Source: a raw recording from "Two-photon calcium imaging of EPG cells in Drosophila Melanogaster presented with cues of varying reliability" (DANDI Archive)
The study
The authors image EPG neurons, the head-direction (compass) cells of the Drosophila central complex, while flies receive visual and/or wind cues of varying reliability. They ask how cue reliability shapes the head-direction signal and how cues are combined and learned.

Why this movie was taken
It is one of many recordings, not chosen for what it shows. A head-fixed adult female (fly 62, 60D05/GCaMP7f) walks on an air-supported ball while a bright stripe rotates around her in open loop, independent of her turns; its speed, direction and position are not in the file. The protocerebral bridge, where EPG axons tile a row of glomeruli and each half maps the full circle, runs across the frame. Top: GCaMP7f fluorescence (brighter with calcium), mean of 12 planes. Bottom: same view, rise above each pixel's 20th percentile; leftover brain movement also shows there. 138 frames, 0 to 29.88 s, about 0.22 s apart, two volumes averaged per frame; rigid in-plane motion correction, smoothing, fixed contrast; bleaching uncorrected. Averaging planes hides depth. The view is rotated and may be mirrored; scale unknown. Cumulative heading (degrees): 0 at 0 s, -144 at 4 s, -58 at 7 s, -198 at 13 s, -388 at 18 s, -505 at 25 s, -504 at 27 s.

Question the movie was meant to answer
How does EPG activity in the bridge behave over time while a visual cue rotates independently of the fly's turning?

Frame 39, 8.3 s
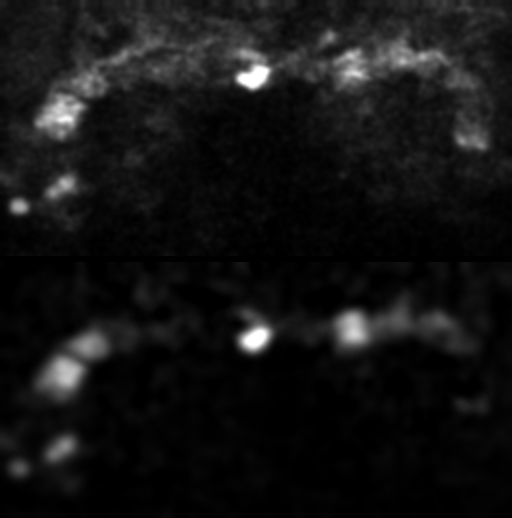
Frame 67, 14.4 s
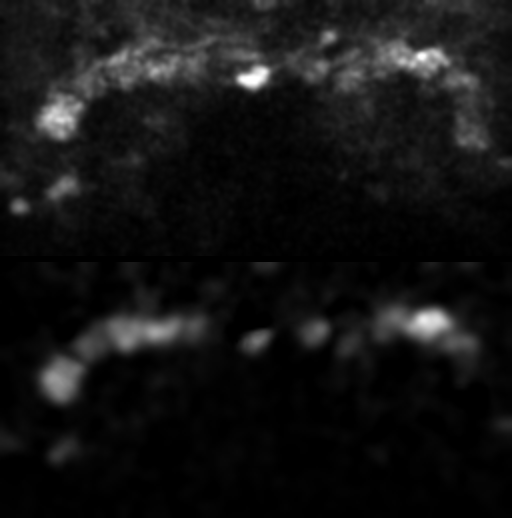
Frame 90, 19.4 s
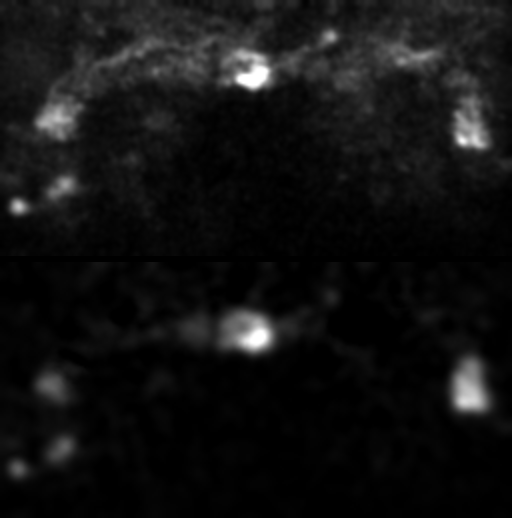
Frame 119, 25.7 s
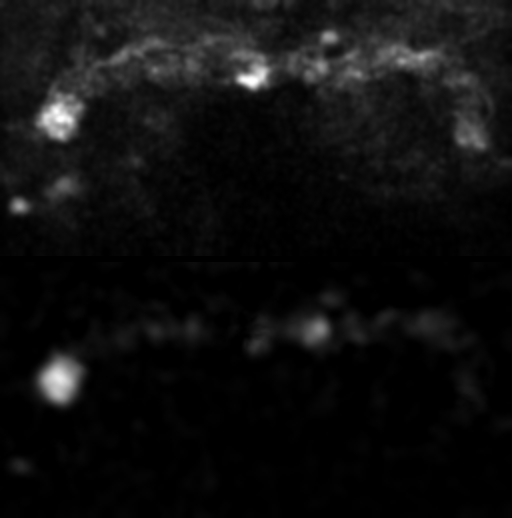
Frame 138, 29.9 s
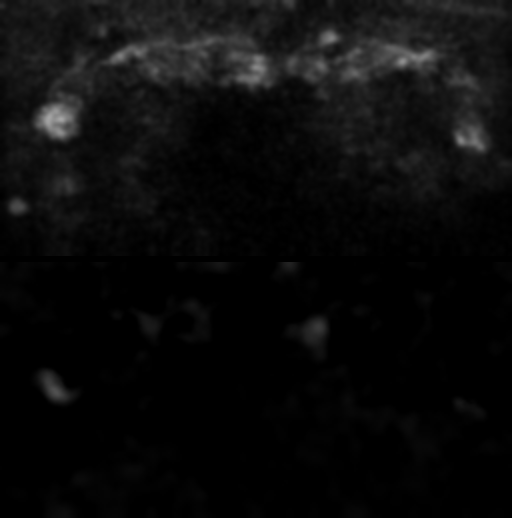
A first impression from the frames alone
The EPG bump circulates in opposite senses early and late, with nearly the same rhythm. Seen: at 8.3-10.0 s and again at 12.6-13.5 s, calcium leaves the starting pair (outermost glomerulus and its partner beside the opposite midline) through the second-outermost glomerulus toward the middle glomeruli (forward). At 18.5-21.4 s and 26.4-29.0 s it leaves across the inner-outer join toward the same middle glomeruli (backward). The starting pair still recurs about every 3.7-4.1 s throughout. Her net turning keeps one sign over most of this span, so it does not supply the reversal. Inference: the stripe may have reversed at equal speed, or the offset and gain between stripe and compass may have changed while the rhythm persisted. If the stripe never reversed, a one-way cue producing opposite bump motion would be unexpected for an anchored compass.

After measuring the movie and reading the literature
Fly compass bump changes direction, keeps its rhythm
In one 30-second recording of one fly watching a circling stripe, activity in her compass neurons went round one way for about two cycles and then the other way for about two, at nearly the same 3.8-second rhythm, but without the stripe's own record we cannot say why.

EPG neurons hold the fly's sense of direction as a bump of activity, repeated in each half of the protocerebral bridge. The test that would explain this movie, bump against stripe position, cannot be run because the file has no stripe log. What follows is one fly and few cycles.

Seen: most glomeruli share a rhythm of about 3.8 s. The bump makes about two forward cycles between 6 and 14 s, then about two backward ones between 15 and 22 s. Both bridge halves agree, the bright midline blob does not matter, and 0 of 400 surrogates matched the split, though the statistic was devised after looking.

The first reader's account is too tidy. There is no net motion in the first 8 s, the change can only be placed within 14-17 s because unwrapped phase and index disagree there, and at 24.6 s the bump leaves by the forward route again. After 22.5 s the halves differ.

Processing is an unlikely source. Residual shift is at most 0.4 px and 0.09 % of pixels saturate. Averaging 12 planes could mix depth and blur routes, but would not by itself reverse their order in time (inference). At 0.22 s a frame, 95 deg/s gives about 21 deg a step, so the stripe period is not aliased. The clip holds all 276 volumes, but the Methods describe 60-s blocks, so a second half may be unseen.

Sense changed in 2 of 2 trials of this fly, the second weakly, and in 0 of 3 trials of other flies. That pattern fits a weakly captured compass, but also a stripe that behaved differently in her trials. A stripe reversal would mirror the order of peaks; several middle glomeruli did not mirror, with the caveat that one shared peak may drive this.

Self-motion alone is a poor account of the main movie: turning keeps one sign and is faster in the backward epoch. A lagged correlation of +0.58 remains unexplained and untested. In her slower trial, forward motion accompanied a fast turn (listed headings).

I put incomplete capture at about 50 % and stripe reversal at about 30 %. The nearest opened paper, the source itself, reports unpredictable bumps early in an inverted-gain conflict. No passage or search result I read reports a sense change during open-loop rotation, but Extended Data Fig. 7 could not be viewed. The stripe log for this trial and her other block at this speed would decide it.

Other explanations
1) The stripe reversed (about 30 %). For: constant speed with a sign change; both trials of this fly change sense mid-file; R2-opposed L6 roughly fits a mirrored phase. Against: L3, L4 and R4 keep phase (possibly through the 17.5 s peak), forward departure at 24.6 s, and 0 of 3 other flies reverse. The slow trial turns at about 10 s by phase, but its 12 s index windows only place the crossing between 12 and 15 s, so timing is weak evidence. 2) Self-motion alone (about 5 %). Against in the main movie: same-second correlation r = -0.13; turning is faster in the backward epoch (about -173 deg, 15-22 s) than in the forward one (about -97 deg, 8-13.8 s). Unexplained: r = +0.58 when bump lags heading by 2 s, opposite in sign to the closed-loop estimate and not tested for significance. For in the slow trial: forward motion accompanies a fast turn, r = -0.28, shift null 0.05. 3) A true flip of the visual map (about 8 %): few cycles and the late forward route argue against a stable flip. 4) Chance route choice per cycle: not excluded; with 2 and 2 cycles a run is not rare (inference), and it is part of incomplete capture. 5) Motion, blob or ROI artefact (about 2 %). The remaining 5 % is unassigned.

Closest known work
PMC12321575 (opened, passages): nearest. Same cells and cue; under inverted closed-loop gain the bump is unpredictable early, then follows heading or the stripe. Left as new: a sense change within seconds at a kept rhythm under open-loop rotation, if the stripe did not reverse. PMC5440168 (opened, keywords): bumps sweep both bridge halves in parallel, as here; the passage returned has no open-loop reversal. PMC12724720 (opened, keywords): plasticity anchoring EPG cells to visual cues; no reversal in the passages returned. PMC11365315 and PMC9286743: abstracts only, models of cue conflict and path integration. PMC4704792 and PMC7753972, likely relevant, were not in the open collection.

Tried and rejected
Heading regression: no consistent sign across movies. Constant speed plus heading gain: 0.40 vs 0.38, no useful gain. PCA ring coordinates: course broadly like anatomical phase. Closed-loop sign: weak. Unwrapped mean speed failed in fly 68 (+3 deg/s, although signed coherence is 0.62 at -185 and 0.42 at +185), so sense there rests on the index. Nine searches gave no title or opening reporting an open-loop bump reversal.

